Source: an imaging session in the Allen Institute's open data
# Most inhibitory cells in upper visual cortex were quieter under flashing gratings than on a blank screen

For an hour, a mouse watched stripes flash on and off while 856 inhibitory neurons in its primary visual cortex were imaged. Then the flashing stopped. Within two seconds the population surged, and nearly two thirds of the cells became more active than in almost any comparable stretch of the task. The mouse had not begun to run.

That moment changes how the preceding hour should be read. Only a small, deep minority of these cells was strongly excited by each flash. The majority sat at a low level that was nonetheless informative. It identified the grating being shown, it jumped when the grating changed, and it drifted for half a minute afterwards, downward near the surface and upward in deep layer 2/3.

## The circuit and the experiment

Cortical inhibitory neurons inhibit one another as well as excitatory cells. Parvalbumin (PV) cells deliver fast inhibition near the cell body. Somatostatin (SST) cells target dendrites and most other interneuron types. Vasoactive intestinal peptide (VIP) cells, common in upper layer 2/3, mainly inhibit SST cells. Layer 1 has its own interneurons, whose sensory responses are tightly controlled by SST cells in auditory cortex (Abs et al., 2018). A stimulus that excites one class can therefore silence another.

In this adult male mouse, the calcium indicator jGCaMP8s was targeted to all inhibitory classes. Nothing in the recording tells them apart, so every assignment of a class below is a guess. Eight planes, each 400 µm across, were imaged about 9.5 times a second. They lay 41 to 314 µm deep, from layer 1 to roughly the base of layer 2/3. Activity is given as ΔF/F, the fractional change in a cell's fluorescence. Cells lying above one another almost never shared a trace, so double counting is negligible.

The mouse was at an early stage of learning to detect changes. A static grating appeared for 250 ms, followed by 500 ms of grey. It repeated a median of 36 times and then turned by 90°. A prompt lick earned water, and licking too early postponed the change. There were four gratings, 4,798 flashes and 106 changes, with 20 seconds of blank screen, presumably the same grey, at either end.

The mouse detected changes but was impulsive. Leaving aside five free rewards, it caught 86 of 101 changes, with a median delay of 0.48 s. It also licked at 38% of repeats that followed a similar pause in licking, and it began a lick bout about every 3.4 s. It fidgeted on its wheel but ran for less than 1% of the task.

## 1. When the flashing stopped, most cells rose and a few dropped

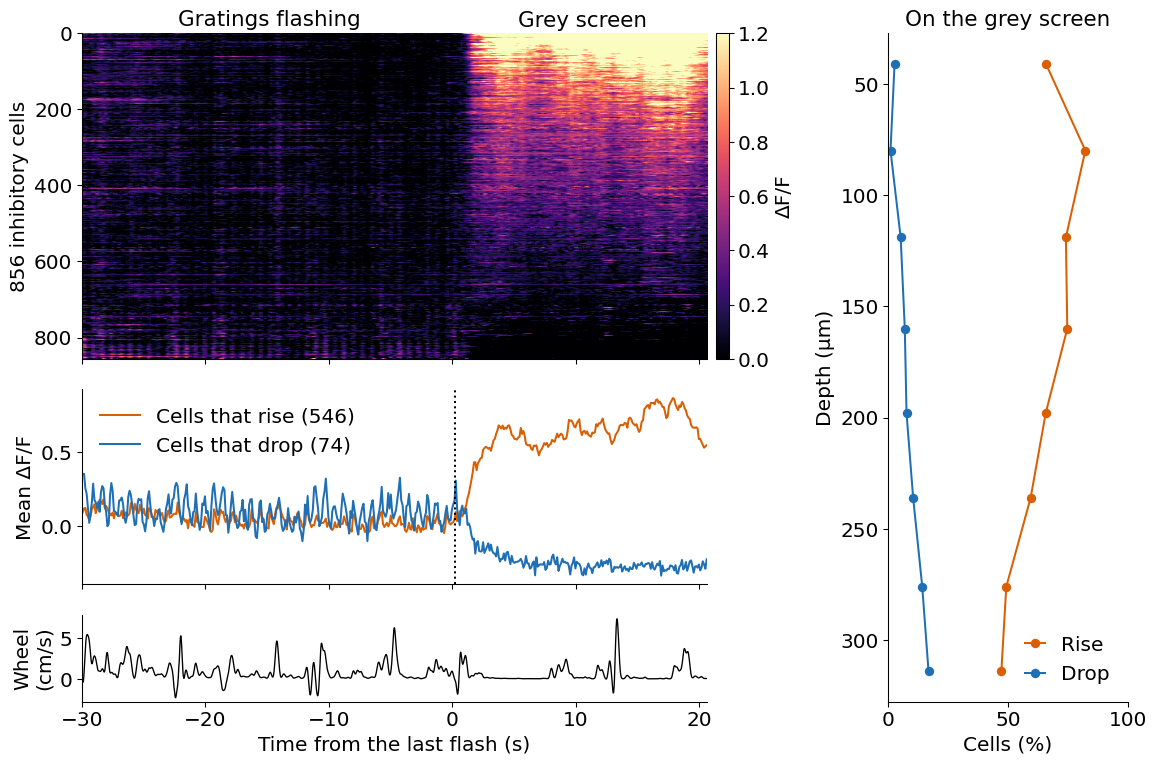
The figure shows the end of the session, with cells sorted by how much they rose. Mean activity went from 0.07 ΔF/F during the task to 0.44 on the blank screen. No equally long stretch of the task exceeded 0.24. In all, 546 cells (64%) rose above the 99th percentile of their own activity in such stretches, and 74 (9%) dropped below the first percentile. The rising cells were halfway up 1.6 s after the last flash began, about 0.9 s after the next was due. They stayed high until the recording ended.

The balance depended on depth. At 80 µm, 82% of cells rose and 1% dropped. At 314 µm, 47% rose and 17% dropped.

Movement does not explain the rise, since the wheel moved about half as much as during the task and licking almost stopped. Nor does stray light from the surrounding mesh of axons and dendrites, the neuropil: 61% of cells still rose with its signal removed in full. The size of the drop is less certain, because the dropping cells dimmed by only about 5% in raw fluorescence while the neuropil around them brightened by 13%.

The blank screen before the task produced a similar pattern across cells (correlation 0.69), although the mouse was running then. The effect was half as large: mean activity was 0.25, and 32% of cells passed their 99th percentile. That activity subsided within about five seconds of the first flash. There were only two blank periods, and pupil size was not available. Surprise at the end of the task may have added to the rise.

Other work offers a mechanism. VIP cells are suppressed by high-contrast gratings, with contrast tuning opposite to that of SST cells (Millman et al., 2020). In trained mice they are also suppressed by familiar images and ramp up when a flash is omitted (Garrett et al., 2020). The surprise here is the extent. VIP cells are a minority of interneurons, and the rise included 66% of the cells in the layer 1 plane, so several classes probably share it. One group may inhibit all the others, or the gratings may reduce the excitation that they all receive.

## 2. A small, deep group followed every flash

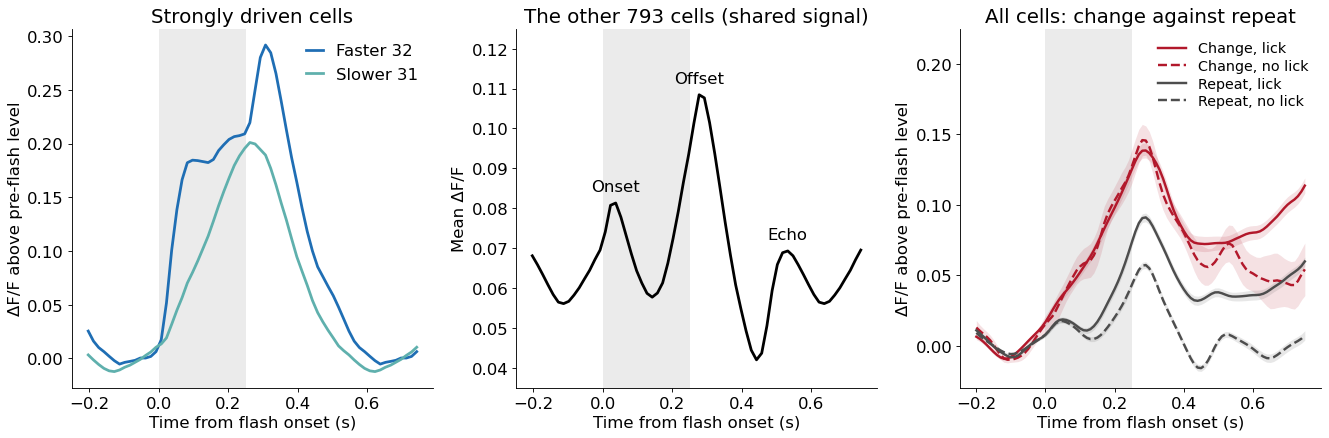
A repeated flash raised the median cell by only 0.016 ΔF/F, much of it neuropil. Just 63 cells (7%) responded by more than 0.1, and 62 of them lay at 198 µm or deeper, in planes that held 55% of the sample. They were broadly tuned: the worst grating typically evoked 54% of the response to the best.

These cells were recruited over about a tenth of a second (left panel; shading marks the flash). Most reached half their response between 35 and 145 ms after the logged onset. The spread is more reliable than the absolute times, which are probably a few tens of milliseconds too short. The faster half jumped when the grating appeared, and 22 of these 32 cells jumped again when it vanished. The slower half climbed throughout the flash, and only 2 of 31 responded to its disappearance.

Quick responses to both edges would suit cells close to the feedforward input, such as PV cells. A gradual climb would suit SST cells, whose excitatory inputs strengthen during a train of spikes.

The flash-driven cells behaved opposite to the majority on the blank screen. Of the 63, 34 dropped and only 3 rose. They are thus the natural candidates for holding the other cells down, although imaging cannot show that connection.

## 3. Each flash left an echo

The remaining cells shared a small waveform with three beats per cycle, about a quarter of a second apart (middle panel). One began before the flash and peaked just after onset. A larger one peaked just after offset, at 285 ms. A third came at 525 ms, when nothing was happening on the screen. This echo was about three times larger when the mouse was still than when it moved the wheel. It kept the same size throughout the hour.

The echo belongs mainly to the neuropil. Removing the surrounding signal in full left a fifth of the raw echo in cell bodies, or a little over half of the one plotted. Because the neuropil signal here comes from inhibitory axons and dendrites, it still reports local inhibitory activity, but it cannot be assigned to particular cells.

Familiar stimuli are known to evoke oscillations near 5 Hz in mouse visual cortex (Gao et al., 2021). The echo may be one cycle of such an oscillation, perhaps a rebound from inhibition. A 250 ms flash would favour it, because the offset would arrive just as the circuit rebounds from the onset. With only one flash duration, that idea remains untested.

## 4. A change recruited many quiet cells, even when the mouse missed it

When the grating turned, the population response during the flash was four times that to the preceding repeat, 0.092 against 0.023 ΔF/F. In all, 517 cells (60%) responded significantly more and only four responded less. With the neuropil removed in full, 37% still responded more. The strongly driven cells gained about a third. The others went from almost nothing to 0.080. On repeats their activity sagged about 135 ms into the flash. On changes the population kept climbing through that moment.

The response followed the stimulus more closely than the decision (right panel of the figure above). Leaving out borderline licks, it measured 0.094 on 83 detected changes and 0.091 on 12 missed ones. Repeats that drew a mistaken lick gave 0.041, and repeats that were correctly ignored gave 0.023. A readout trained to tell changes from repeats, tested on other trials, flagged 87% of detected changes and 83% of missed ones. It flagged only 2% of the repeats that drew a lick. Overall activity alone was less discriminating, flagging 31% of those repeats and 12% of ignored ones.

The mouse's false alarms thus rarely carried the full pattern of a change. Their extra activity could be a weak false signal or the start of the movement. The few misses occurred with the signal present, so they probably arose in how it was used, or in the will to respond.

The simplest mechanism is adaptation of the inputs. Repetition would weaken excitation for one orientation, leaving inhibition to dominate. The other orientation would then arrive through rested synapses. No explicit prediction is required.

## 5. Over half a minute, activity shifted from the surface to deep layer 2/3

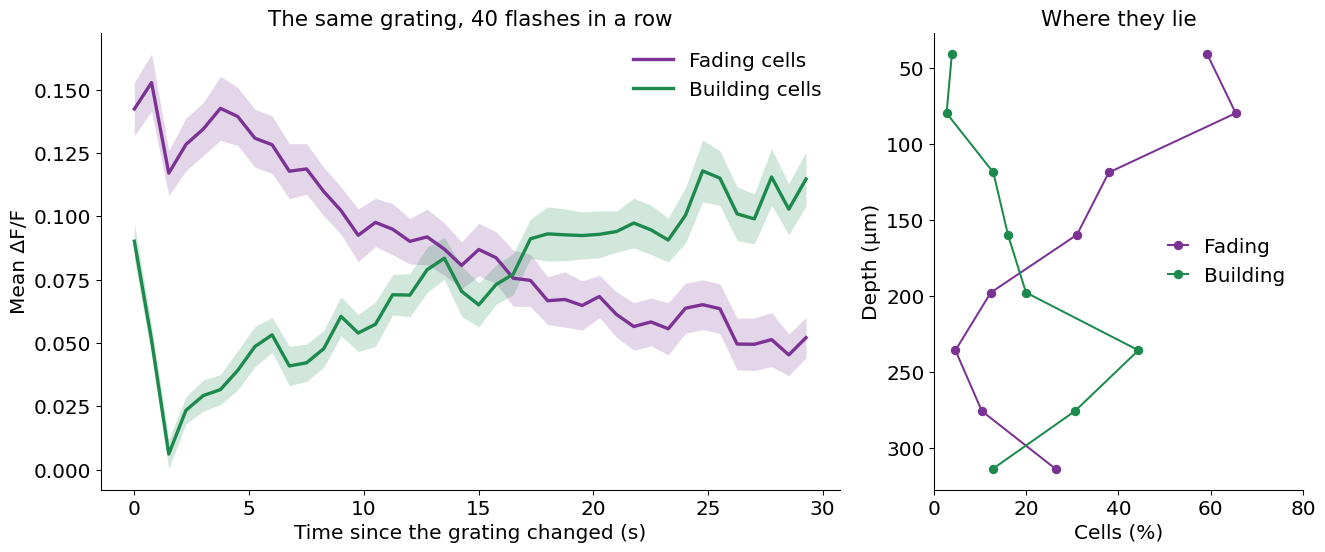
In 45 runs, the same grating repeated at least 40 times after a change. Between 4–10 s and 23–30 s into these runs, mean activity barely changed. Underneath that average, 251 cells (29%) faded and 160 (19%) built up. Randomly placed stretches of the session never yielded more than 27 such cells.

The figure shows the two groups in runs that were not used to identify them. Fading cells fell from 0.124 to 0.055 ΔF/F, declining in 42 of the 45 runs. Building cells responded briefly to the change, collapsed within two seconds, and then climbed. Between the same two windows they went from 0.046 to 0.105, rising in 41 runs.

The groups lay at different depths. In the top two planes, 63% of cells faded and 3% built up. At 236 µm the proportions were 5% and 44%. The gradient was not a simple one: at 314 µm, fading cells again outnumbered building cells, 26% to 13%.

Licking and wheel movement could account for roughly a fifth to a half of each trend, depending on how long their effects last. Both trends were present in raw fluorescence and were much weaker in the neuropil. In 86 cells the trend depended on the grating's orientation, which a slow shift of the tissue would not produce.

Two results argue against ordinary sensory adaptation as the whole account. The brief flash responses of the driven cells stayed constant, at about 0.17, from the first few repeats to the fortieth flash. Fading was also as strong for a cell's non-preferred orientation as for its preferred one.

All 45 long runs began with a reward, so time since a change was also time since water. The 15 unrewarded changes initially shifted both groups in the same directions as rewarded ones, but those runs were too few and short to settle the matter.

One interpretation is that a change, or its reward, excites layer 1 and VIP cells, and that SST cells take over as this excitation wanes. In layer 4, SST cells grow more active as a grating becomes familiar over days (Hayden et al., 2021). However, during a short, continuous high-contrast stimulus, VIP and PV cells build up while most SST cells decline (Heintz et al., 2022), which would suggest other identities. The two groups here were also only modestly opposed in their fluctuations (correlation −0.21 over 3 s, −0.40 over 20 s). Whatever their classes, which interneurons were active depended on events half a minute earlier.

## 6. The standing activity identified the grating, even between flashes

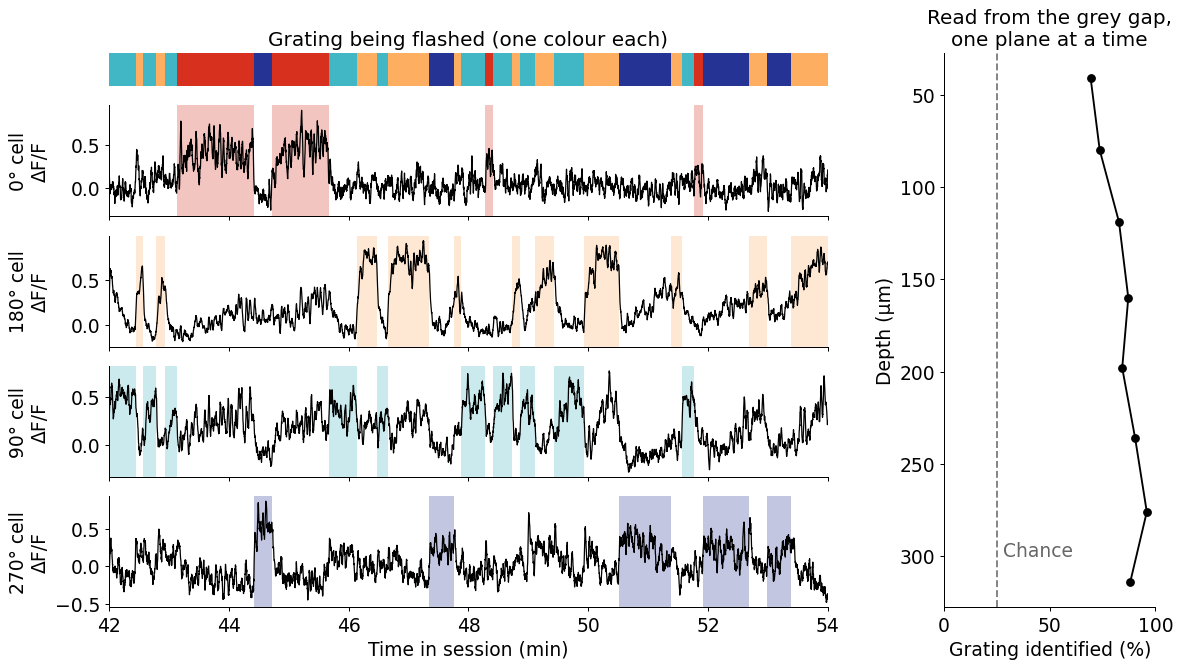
Inhibitory cells are often described as poorly selective, yet 69% of these cells had different mean activity under the four gratings. The figure shows the most selective cell for each grating, with its preferred runs shaded. A typical selective cell differed far less, by 0.08 ΔF/F between its best and worst gratings.

Orientation was only part of the preference. Gratings 180° apart have stripes of the same orientation, presumably with the light and dark bars displaced. While 44% of cells distinguished the two orientations, just as many distinguished 90° from 270°, and 19% distinguished 0° from 180°. The task never asked for these last two distinctions. Licking and wheel movement were similar under all four gratings, and neighbouring cells had almost unrelated preferences.

The differences outlasted the flash. At 350–400 ms into the grey gap, selective cells retained 79% of the difference between their best and worst gratings. Once a grating had repeated a few times, a single gap identified it with 99% accuracy in held-out runs, where chance is 25%. The layer 1 plane alone gave 69%, and the plane at 276 µm gave 96%. After a change, the population pattern moved 37% of the way to its new form on the first flash and 74% by the fourth. It took about eight seconds to reach 90%.

Sensitivity to bar position suggests that many interneurons draw on inputs that are biased toward light or dark at particular places. The persistence could let the circuit compare one flash with the next. But the differences grew during each flash and decayed through each gap, as lingering calcium would, so the cells need not have kept firing.

## 7. Movement lifted most cells, but in a different pattern from the blank screen

Small movements mattered even in a mouse that hardly ran. Mean activity was 0.04 ΔF/F when the wheel was still and 0.11 when it moved. Around lick bouts that earned nothing, 81% of cells became more active (about 60% with the neuropil removed in full), about three times as strongly in the deepest planes as at the surface. The blank screen had the opposite depth profile, and a cell's rise with movement barely predicted its rise on the blank screen (rank correlation −0.13). Movement probably acts through a separate route, such as neuromodulatory or motor-related input.

There were exceptions. In the two largest surges of the task, each lasting about ten seconds and accompanied by wheel movement, the blank-screen cells rose to 0.33 despite the continuing flashes. The pattern across cells resembled the blank-screen pattern (correlations 0.46 and 0.56), and the driven cells lost a third to a half of their flash response. Strong arousal may briefly tip the circuit into the same state. The mouse might also have groomed or partly closed its eyes.

## 8. An hour of repetition did not wear the responses down

The driven cells responded 24% more strongly in the last quarter of the session than in the first, and 61 of the 63 increased. Their overall brightness rose by 8% as well, so a slow optical change may contribute. The mouse changed too, missing 3 of 51 changes in the first 40 minutes and 12 of 50 afterwards. The growth could therefore reflect waning engagement as easily as a strengthening of inhibition to familiar stimuli. The population's change response showed no clear trend. The grating code was stable too: patterns from the first half hour identified gratings in the second with 99% accuracy.

## What this suggests about the circuit

In this one mouse, a few deep interneurons tracked each flash, while most of the others were far below their blank-screen activity for nearly the whole task. That majority carried slower information: which grating was repeating, whether it had just changed, and how long ago a change or reward had occurred. The working hypothesis is that the flash-driven minority keeps the majority suppressed. It predicts that silencing those deep cells during the task would reproduce the surge seen when the screen went blank.

